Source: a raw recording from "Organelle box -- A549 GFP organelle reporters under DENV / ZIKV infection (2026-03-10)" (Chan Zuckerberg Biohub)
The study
Live A549 human lung adenocarcinoma cells, each well carrying one GFP-tagged organelle marker, were imaged in 3D every 6 h on a spinning-disk confocal, in two uninfected wells, one with Dengue virus and one with Zika virus. With this marker there are 16 Zika fields (well D5), 16 Dengue fields (C5) and 29 uninfected fields (A5, B5).

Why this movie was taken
It is one field of many in a time-course collection pairing organelle reporters with label-free phase; it was not chosen for what it shows and may be uneventful. Well D5, Zika virus. Left: GFP-tagged G3BP1, a marker for stress granules, as a maximum projection that may not span the full cell depth (gamma 0.7, fixed contrast, brightest parts can saturate). Right: label-free phase, one plane. Four frames, at 0, 6, 12 and 18 h after the first; filming began a few hours after virus was added, exact delay and dose not given. 0.353 µm per pixel. No channel reports which cells are infected. Cells can move, divide or detach unseen between frames. No correction for bleaching, drift or focus.

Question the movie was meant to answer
In a well given Zika virus, does the distribution or brightness of G3BP1, or the cells' number and shape, change over 18 h, and in which cells?

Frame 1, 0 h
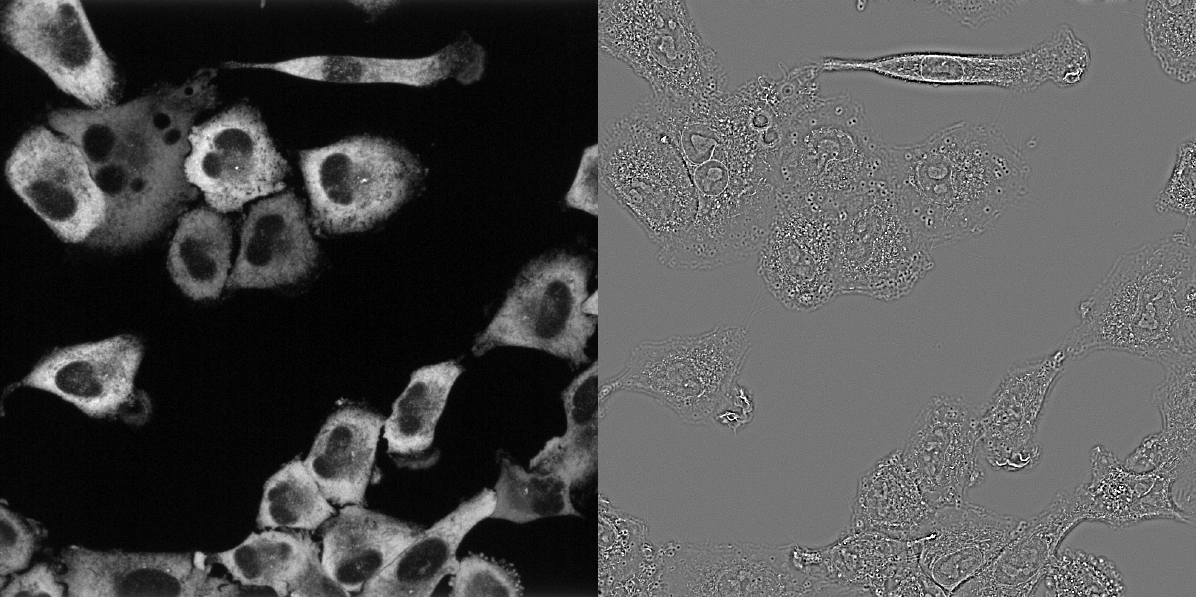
These A549 lung carcinoma cells carry GFP-tagged G3BP1, an RNA-binding protein that is normally spread through the cytosol. When translation initiation stalls, for example after PKR senses double-stranded RNA and eIF2α is phosphorylated, G3BP1 binds the released mRNA and condenses with it into stress granules. Zika copies its RNA on remodelled ER membranes, which could trigger that response, but work in other cells shows that Zika often blocks granule assembly and that its capsid and RNA can engage G3BP1. The series therefore asks whether G3BP1 condenses, stays dispersed or changes in amount, and whether the cells survive.

At this first time point, a few hours after virus was added, the cells look largely unstressed. G3BP1 fills the cytoplasm and is low in the nuclei, with only tiny specks, the clearest beside one cell's nuclei; these are too few and small to call a stress-granule response. Brightness differs severalfold between neighbours, probably from unequal reporter expression. One broad, dim cell has several round spaces that exclude G3BP1; the larger ones are probably nuclei, the smaller ones vacuoles or micronuclei. The cells are spread and attached, and one is stretched with a broad lamella, as in migration. Nothing here identifies infected cells.

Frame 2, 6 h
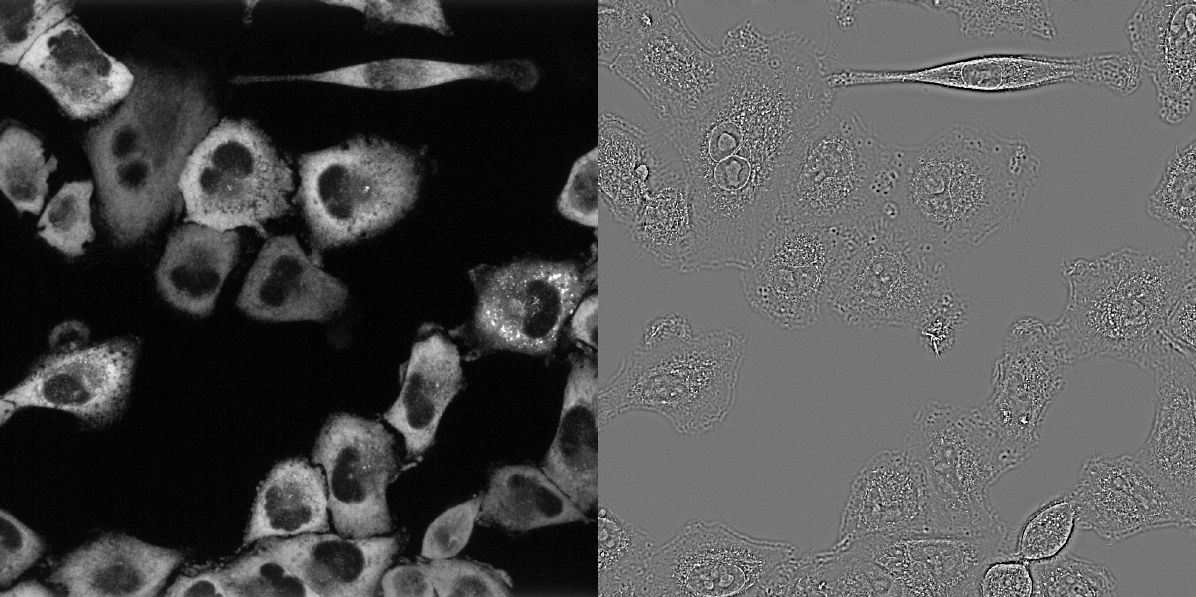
One A549 cell at the right has reorganised its G3BP1: dozens of small bright foci now crowd the cytoplasm around its nucleus, where the signal was nearly even at 0 h. These are probably stress granules, formed when stalled translation frees mRNA for G3BP1 to bind. Viral RNA sensed by PKR could cause this, but so could an unrelated stress. Reporter overexpression alone is a weaker explanation, since this cell was not among the brightest at 0 h. It remains spread and attached, so the response has not visibly cost it its shape.

Nearly all its neighbours keep G3BP1 dispersed, which fits either no infection or infection without granule assembly. Proliferation probably continues: two smaller cells replace one bright cell beside the broad, dim one, and a compact, touching pair at the lower right resembles recent daughters. The broad cell keeps its two nuclei but has lost the smaller G3BP1-free spaces, so those were more likely vacuoles than micronuclei.

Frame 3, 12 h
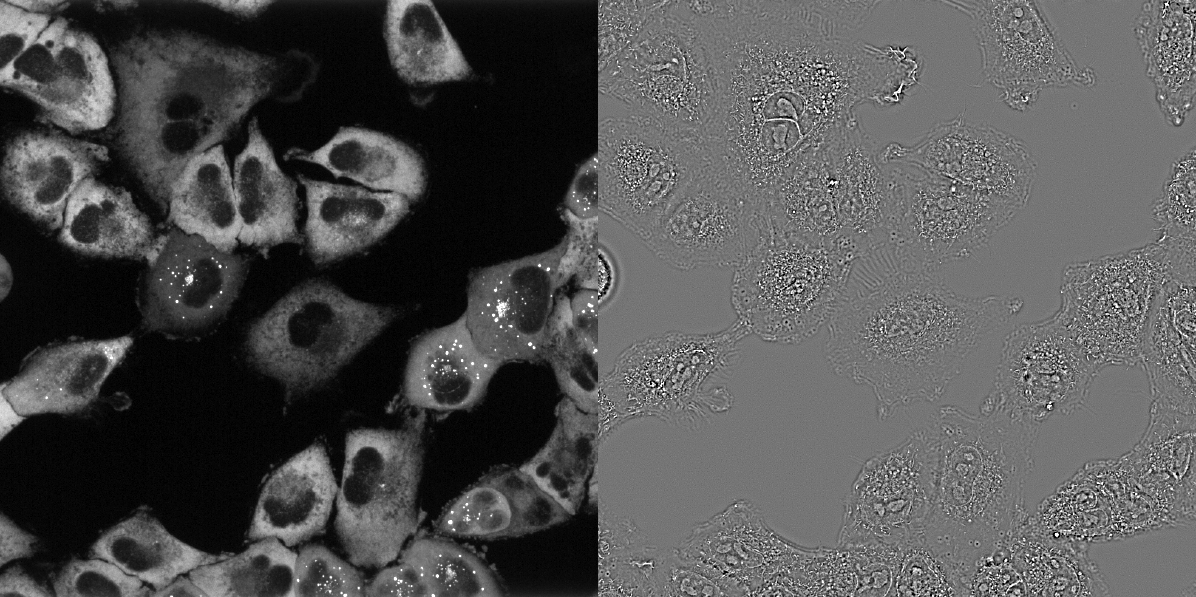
G3BP1 condensation has spread from one cell to a minority of the population, about ten of some thirty cells. The cell that responded first now holds about half as many foci. They are brighter, rounder and better separated, with one clump beside its nucleus, but typically still about 1 µm across. Because their total area has also halved, fusion alone does not explain the change; many foci have probably shrunk, dissolved or re-formed. Round, compact foci could be stress granules, but A549 cells sensing double-stranded RNA can instead form small spherical RNase L-dependent bodies that also carry G3BP1 and do not need PKR (PMC7008361). Its lower-left neighbour, cells along the right edge and lower right, and a separate cell below the broad binucleate one also carry discrete foci. The last had even G3BP1 at 6 h and was not especially bright, which again argues against overexpression; its diffuse signal fell by about a quarter as foci appeared.

This staggered, cell-by-cell onset would fit viral RNA being sensed at different times, though infection remains unproven. The grouping at the right could reflect local exposure or related cells.

Cells with dispersed G3BP1 probably still divide: adjacent pairs replace two bright single cells beside the broad one. In the lower cell of the right-hand pair, G3BP1 is already gathering in a faint speckled cluster by the nucleus. Foci-bearing cells remain attached, so condensation has not yet brought obvious death.

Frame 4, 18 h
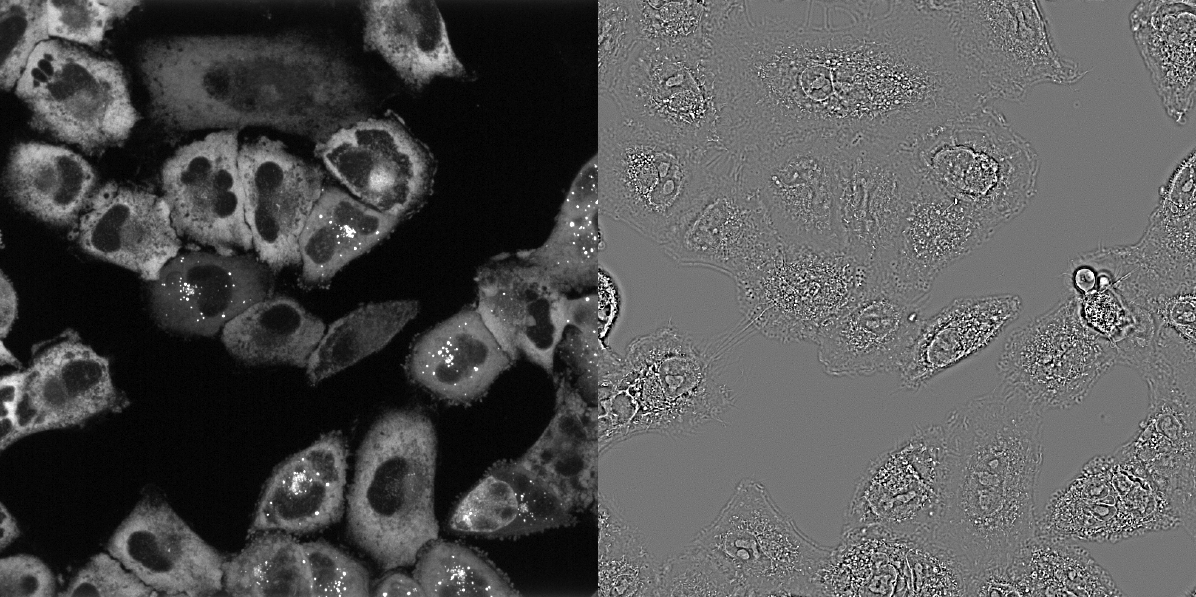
G3BP1 condensation has reached more cells, still a minority. The lower cell of the right-hand pair, which held only a faint cluster at 12 h, and a cell at lower centre now have bright foci crowded near the nucleus. A cell at the bottom edge and the dim binucleate cell at lower right have gained foci too. The cell below the broad one and the first responder's lower-left neighbour keep theirs, so granules persist or keep re-forming, as in prolonged translation block or RNA decay.

The first responder can no longer be identified. Phase shows a shrunken, refractile, blebbed body at its place, over a cell with mostly dispersed G3BP1, so a cell has probably died there. The first responder may be that cell, may have lost its granules, or may have moved into the dim, foci-bearing cell just beyond.

Two cells show another change. The upper cell of the right-hand pair has an irregular G3BP1-free space around its nucleus, bounded by a sharp refractile edge, and the cell at the left edge, with few foci at 12 h, now has large G3BP1-free compartments and no bright foci, if it is the same cell. Both are probably vacuolating; Zika can cause ER-derived vacuoles in other cells (PMC6971992). The dim central cell has probably divided, since two smaller cells replace it. Infection remains unproven.

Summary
G3BP1 is normally dispersed in A549 cytoplasm and condenses with stalled mRNA when translation initiation fails. At 0 h, G3BP1 was dispersed apart from tiny perinuclear specks, which uninfected cells also show. By 6 h, one spread cell at the right held dozens of small, irregular foci. By 12 h, it held about half as many, brighter and rounder but still about 1 µm across, and a minority of cells elsewhere had joined it. By 18 h, at least four more cells had bright foci, while the cell below the broad binucleate one and the first responder's lower-left neighbour had kept theirs since 12 h. The foci are probably stress granules or, for the later round ones, RNase L-dependent bodies, which A549 cells form on sensing double-stranded RNA (PMC7008361). Staggered onset would fit Zika RNA being sensed at different times, although Zika usually restrains stress granules: in one A549 study about 10% of infected cells had them at 24 h (PMC10830107).

Most cells kept G3BP1 dispersed, and some probably divided. By 18 h a cell had probably died at the first responder's place, but whether it was that cell is unclear, since a dim, foci-bearing cell lies just beyond. Two cells had large G3BP1-free spaces, probably vacuoles.

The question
Yes for distribution, in a minority of cells: one at 6 h, about ten of some thirty at 12 h and about thirteen at 18 h, mainly along the right and lower right but also near the broad cell and at lower centre. Bright compact foci rose from 4 to 79 in the field. Four uninfected fields from two wells never exceeded 7 in any frame and held no cell with scattered bright foci, whereas a second field of this Zika well had several such cells by 6 h. The response is therefore associated with the virus-treated well, not with imaging or the reporter alone, though only one Zika well was sampled. Foci-bearing cells often lose diffuse G3BP1. Across the field, median signal within cells falls by about a fifth, only modestly more than in uninfected fields (a rise of 12% to a fall of 13%), so bleaching, spreading and condensation cannot be separated. Cell number does not visibly fall, as probable divisions offset any loss. Most foci-bearing cells stay spread and attached. Without an infection marker, infection of the foci-bearing cells is not established, nor is whether the dispersed cells are uninfected or suppressing granules.

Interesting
1. The first responder's diffuse G3BP1 fell about 20% by 6 h and then hardly changed, and the cell below the broad one lost about 25% as foci appeared. G3BP1 may be drawn into granules, or reporter synthesis may fall with translation. The dimming is fairly clear; its cause is not. Measure total and soluble signal in full 3D alongside puromycin labelling.

2. Probable sisters diverged: one bright cell at 6 h became a pair by 12 h, when the lower had a faint perinuclear cluster. At 18 h only the lower held bright foci, while the upper had a sharply bounded G3BP1-free space around its nucleus. This could reflect unequal viral load or timing, with a vacuole or remodelled ER excluding G3BP1. Confidence is moderate for the lineage, low for the cause. Image every few minutes, then stain NS3, double-stranded RNA and ER.

3. Irregular foci at 6 h gave way to round, compact ones in the first responder. RNase L can shrink preformed stress granules to the size of RNase L-dependent bodies (PMC7008361), so it may have done so here; granule maturation is the alternative. The change of form is fairly clear in one cell, the mechanism a guess. Test with RNase L- and PKR-knockout cells, and stain PABPC1 and poly(A) RNA.

